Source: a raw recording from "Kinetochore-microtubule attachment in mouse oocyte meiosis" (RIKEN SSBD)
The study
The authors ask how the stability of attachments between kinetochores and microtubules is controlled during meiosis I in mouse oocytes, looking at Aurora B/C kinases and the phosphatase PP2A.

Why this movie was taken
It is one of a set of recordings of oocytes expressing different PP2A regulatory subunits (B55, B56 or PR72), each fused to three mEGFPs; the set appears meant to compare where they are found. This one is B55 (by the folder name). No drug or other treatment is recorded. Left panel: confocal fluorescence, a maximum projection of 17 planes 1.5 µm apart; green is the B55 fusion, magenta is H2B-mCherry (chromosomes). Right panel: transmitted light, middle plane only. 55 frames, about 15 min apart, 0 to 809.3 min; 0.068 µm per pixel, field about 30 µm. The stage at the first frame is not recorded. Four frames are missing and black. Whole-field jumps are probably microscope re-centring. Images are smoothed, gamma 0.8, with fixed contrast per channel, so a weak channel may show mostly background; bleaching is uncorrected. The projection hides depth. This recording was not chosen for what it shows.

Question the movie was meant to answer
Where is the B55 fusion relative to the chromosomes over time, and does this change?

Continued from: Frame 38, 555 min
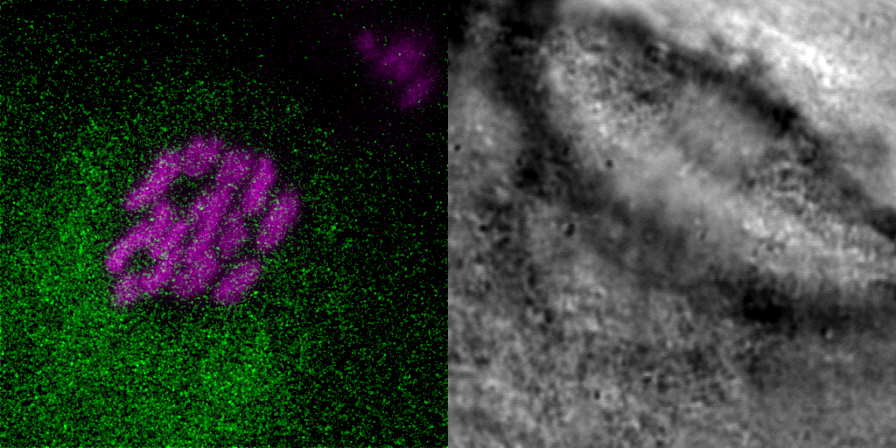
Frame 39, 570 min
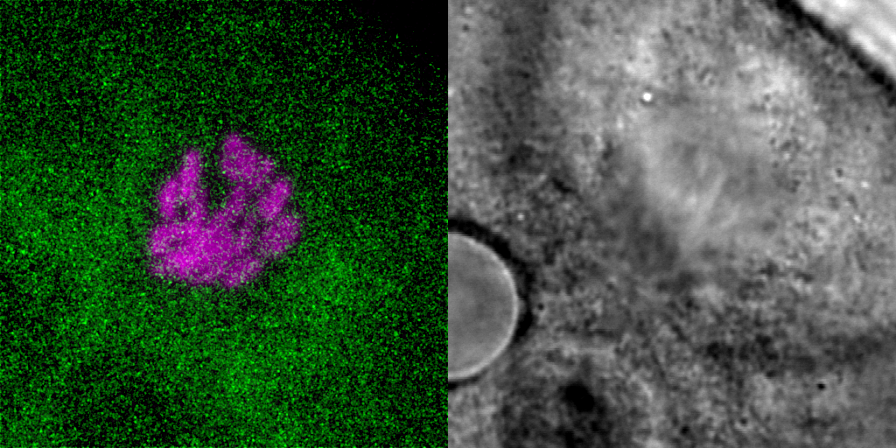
The oocyte now shows one chromosome set, which is probably the retained one gathering together after anaphase I. The set has tightened from about 13 by 11 µm to 10 by 10 µm, with its rods merged at one side and a few still projecting as arms from the other. Mouse oocytes normally go straight into meiosis II, so this clumping is probably a brief telophase step before a new spindle sorts the dyads, though tilt could also pack the projection. Faint slanted streaks in the granule-free zone over the set suggest that spindle fibres persist, or are the chromosome arms themselves.

The distant set and both dark boundaries are gone from view, with granular cytoplasm reaching a cell edge about 17 µm away. Re-centring, refocusing or rotation probably moved them out of range; this frame cannot confirm polar body extrusion or exclude overlap of the two sets.

The B55 fusion is much stronger beside the chromosomes, its signal there roughly doubled since 555 min, which is more than H2B-mCherry gained. It dips over the chromosome mass instead of gathering on it. The changed view may contribute, but soluble protein may also be filling the space left by the shrinking spindle.

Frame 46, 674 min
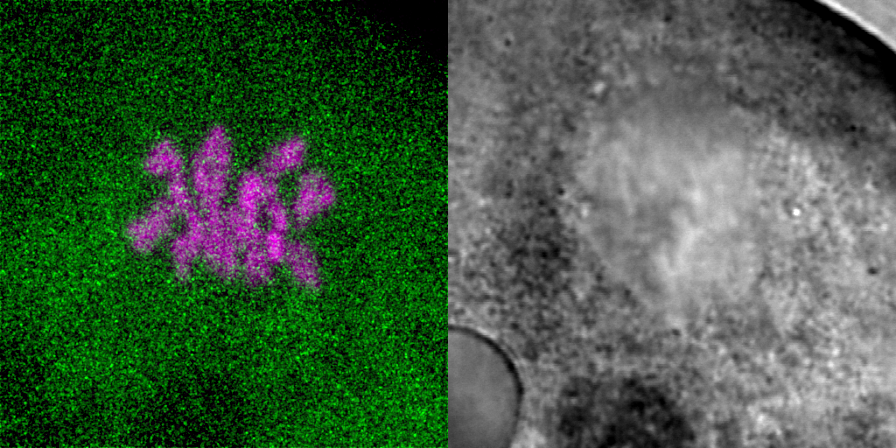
The oocyte has probably gone straight into meiosis II: its chromosomes scattered over a new spindle and are now being gathered again. The telophase clump, about 10 µm across, persisted to 599 min, then opened by 629 min into condensed rods spread over about 17 by 22 µm. Expansion in both directions rules out tilt alone. Streaks run parallel to the long axis of this spread and are clearest at 644 min, so they are probably spindle microtubules moving the dyads along them, as in prometaphase II of other mouse oocytes.

By 659 min the group had tightened to about 14 by 11 µm, and one outlying body near the cell edge joins the rest by 674 min, when contraction has paused. Congression is likely but incomplete, with no clean metaphase II plate. Overlap prevents a count, and the polar body set stays out of view, so correct segregation and extrusion remain unproven.

The B55 fusion shows no spots on even the isolated chromosomes, but its distribution has changed: beside the chromosomes it is now at least as strong as in the cytoplasm farther out, unlike in late meiosis I, when it was about half. The meiosis II spindle therefore does not visibly exclude it. A separate gap in B55 beside the spindle matches a dark cytoplasmic inclusion, which may exclude it or block light.

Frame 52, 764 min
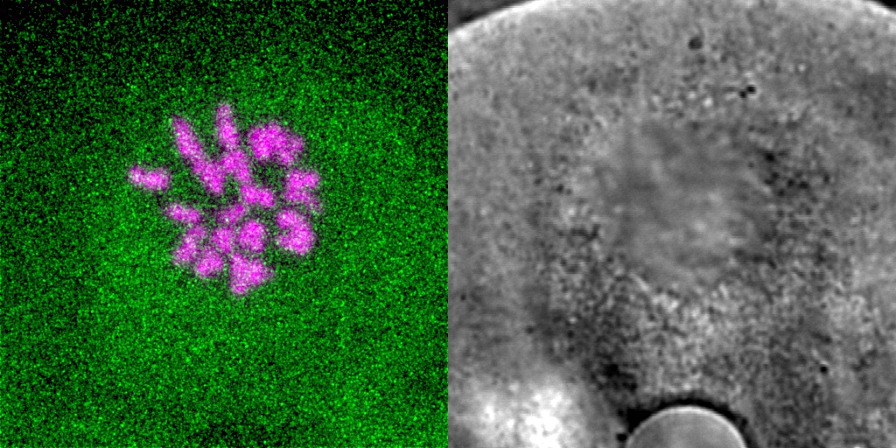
The oocyte is organising its chromosomes into a rounded rosette, probably a metaphase II plate turning toward a view along the spindle axis. At 689 to 719 min the rods still jutted from a crowded centre and streaks ran along an elongated granule-free zone. From 734 min the rods separated in projection, and by 764 min that zone is nearly round and mottled, with several rods on one side pointing outward. The group stays about 13 µm across, so turning and local rearrangement explain this better than further congression. Mouse centromeres lie at chromosome ends, so arms radiating from a plate would fit.

About 17 to 20 bodies are now distinguishable, close to the 20 dyads expected after one division, which argues against the overlap of both sets I left open at 570 min. Exact segregation remains unproven. There is no sign of sister separation; unfertilised mouse oocytes normally arrest here.

The B55 fusion is now strongest in the region around the chromosomes, dips slightly over them, and falls off toward the nearby cell edge. It has brightened since 689 min, but H2B-mCherry brightened too, so shallower imaging may contribute. Well-separated chromosomes still carry no B55 spots.

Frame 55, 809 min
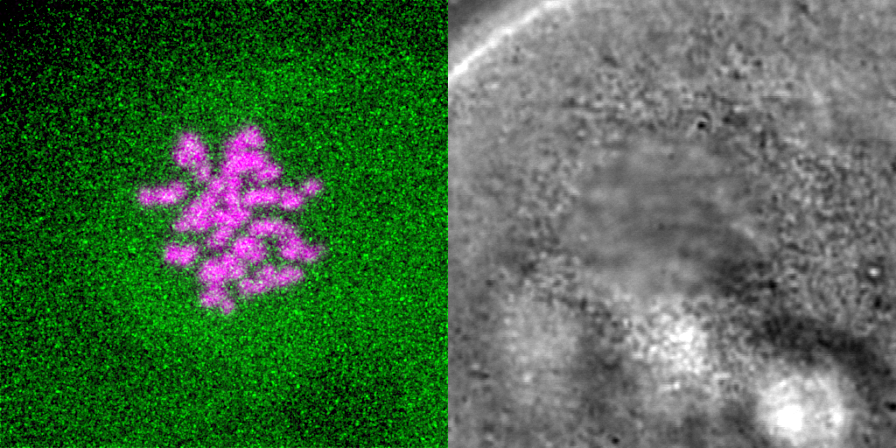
The oocyte is still holding its chromosomes in meiosis II, and the group has turned or rearranged again without any sister separation. The open rosette closed up gradually, and by 809 min most rods lie crosswise, jutting from a crowded centre. The granule-free zone has lengthened slightly in the same direction and shows faint parallel streaks, probably spindle fibres, so the spindle may be tipping back toward a side view. Yet the group stays about 12.5 to 13 µm across in both directions. A compact plate seen from the side should look narrow, so my metaphase II plate at 764 min is now less secure: the view may be oblique, or dyads may still be spread along the spindle.

The B55 fusion again forms no spots and stays strongest just around the chromosomes. Across the recording it lost its nuclear exclusion at envelope breakdown, then weakened among the bivalents to less than half the surrounding level in late meiosis I, and returned around the chromosomes in meiosis II. None of these shifts was enrichment on chromosomes, though a weak kinetochore pool could remain below the noise.

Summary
Meiosis I must pull paired homologues to opposite poles, so bivalents first need spindle attachments that can be corrected and then stabilised. This oocyte began in prophase I arrest, with its nucleus intact at 0 min. Chromatin condensed before the envelope broke down between 45 and 60 min, probably through rising Cdk1 activity, and bivalents became distinct by about 120 min. They opened into a ring around a chromatin-free middle (150 to 225 min), probably pushed outward by microtubules, then spread into a flat array of 20 by 360 min. The array turned about 20° one way and back (375 to 420 min), tightened (450 to 465 min) and apparently tipped into side view. One bivalent strayed toward a pole (495 to 510 min). Homologues separated between 525 and 540 min. One set clumped (570 to 599 min), scattered as condensed rods (629 min) and regathered (659 to 674 min) without decondensing, consistent with direct entry into meiosis II. No sister separation was visible by 809 min. The spindle was unlabelled, and polar body extrusion was not confirmed.

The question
The B55 fusion was cytoplasmic and kept out of the nucleus at 0 min, then flooded the former nuclear space by 60 min. During meiosis I it weakened among the bivalents, from parity with the surrounding cytoplasm at 135 to 150 min to less than half of it at 360 min, while H2B-mCherry stayed almost steady. It recovered after anaphase and by 674 to 809 min was strongest around the meiosis II chromosomes. At no stage did it gather on them. The movie therefore argues against strong chromosomal recruitment but shows that B55 is not constant around the spindle. In a B56 oocyte recorded in the same format, spots on the chromosomes are visible in both divisions, so a strong kinetochore pool should have been seen; B56 is also the subunit known to act at oocyte centromeres (PMC7072534). Noise, projection, unmarked kinetochores and the lack of an untagged control still leave room for a weak pool. The movie cannot show B55-PP2A activity.

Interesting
1. Large, round bivalents lay at the array's edge and smaller ones inside (about 6.5 against 3.8 µm² at 360 min). Two other B55 oocytes show the same trend more weakly. Microtubule pushing may sort bivalents by size, though end-on views could mimic this. I am fairly confident in the pattern and unsure of the cause. Measuring bivalent volumes in 3D across oocytes, with and without chromokinesin Kid, would test it.

2. B55 near the chromosomes fell by more than half through meiosis I and rose again in meiosis II. Three other B55 oocytes do the same, and in at least two of them the surrounding cytoplasm dims as well, so a changing soluble pool may explain it better than exclusion by the spindle. Protein turnover, new translation, bleaching and imaging depth are all possible. In sea star oocytes PP2A-B55 activity is low in meiosis I and returns at the transition to meiosis II (PMC8370769); whether B55 level contributes here is a guess. Measuring endogenous B55 by stage, beside an untagged 3mEGFP control, would test it.

3. Chromatin condensed by 45 min while B55 was still outside the nucleus. In current models of mitotic entry, Greatwall and cyclin B-Cdk1 are activated in the nucleus away from cytoplasmic B55 (PMC9465306), so this separation might let nuclear Cdk1 substrates become phosphorylated early. The order is fairly clear, the function speculative, and the tag may cause the exclusion. Staining endogenous B55 and targeting B55 to the nucleus would test it.

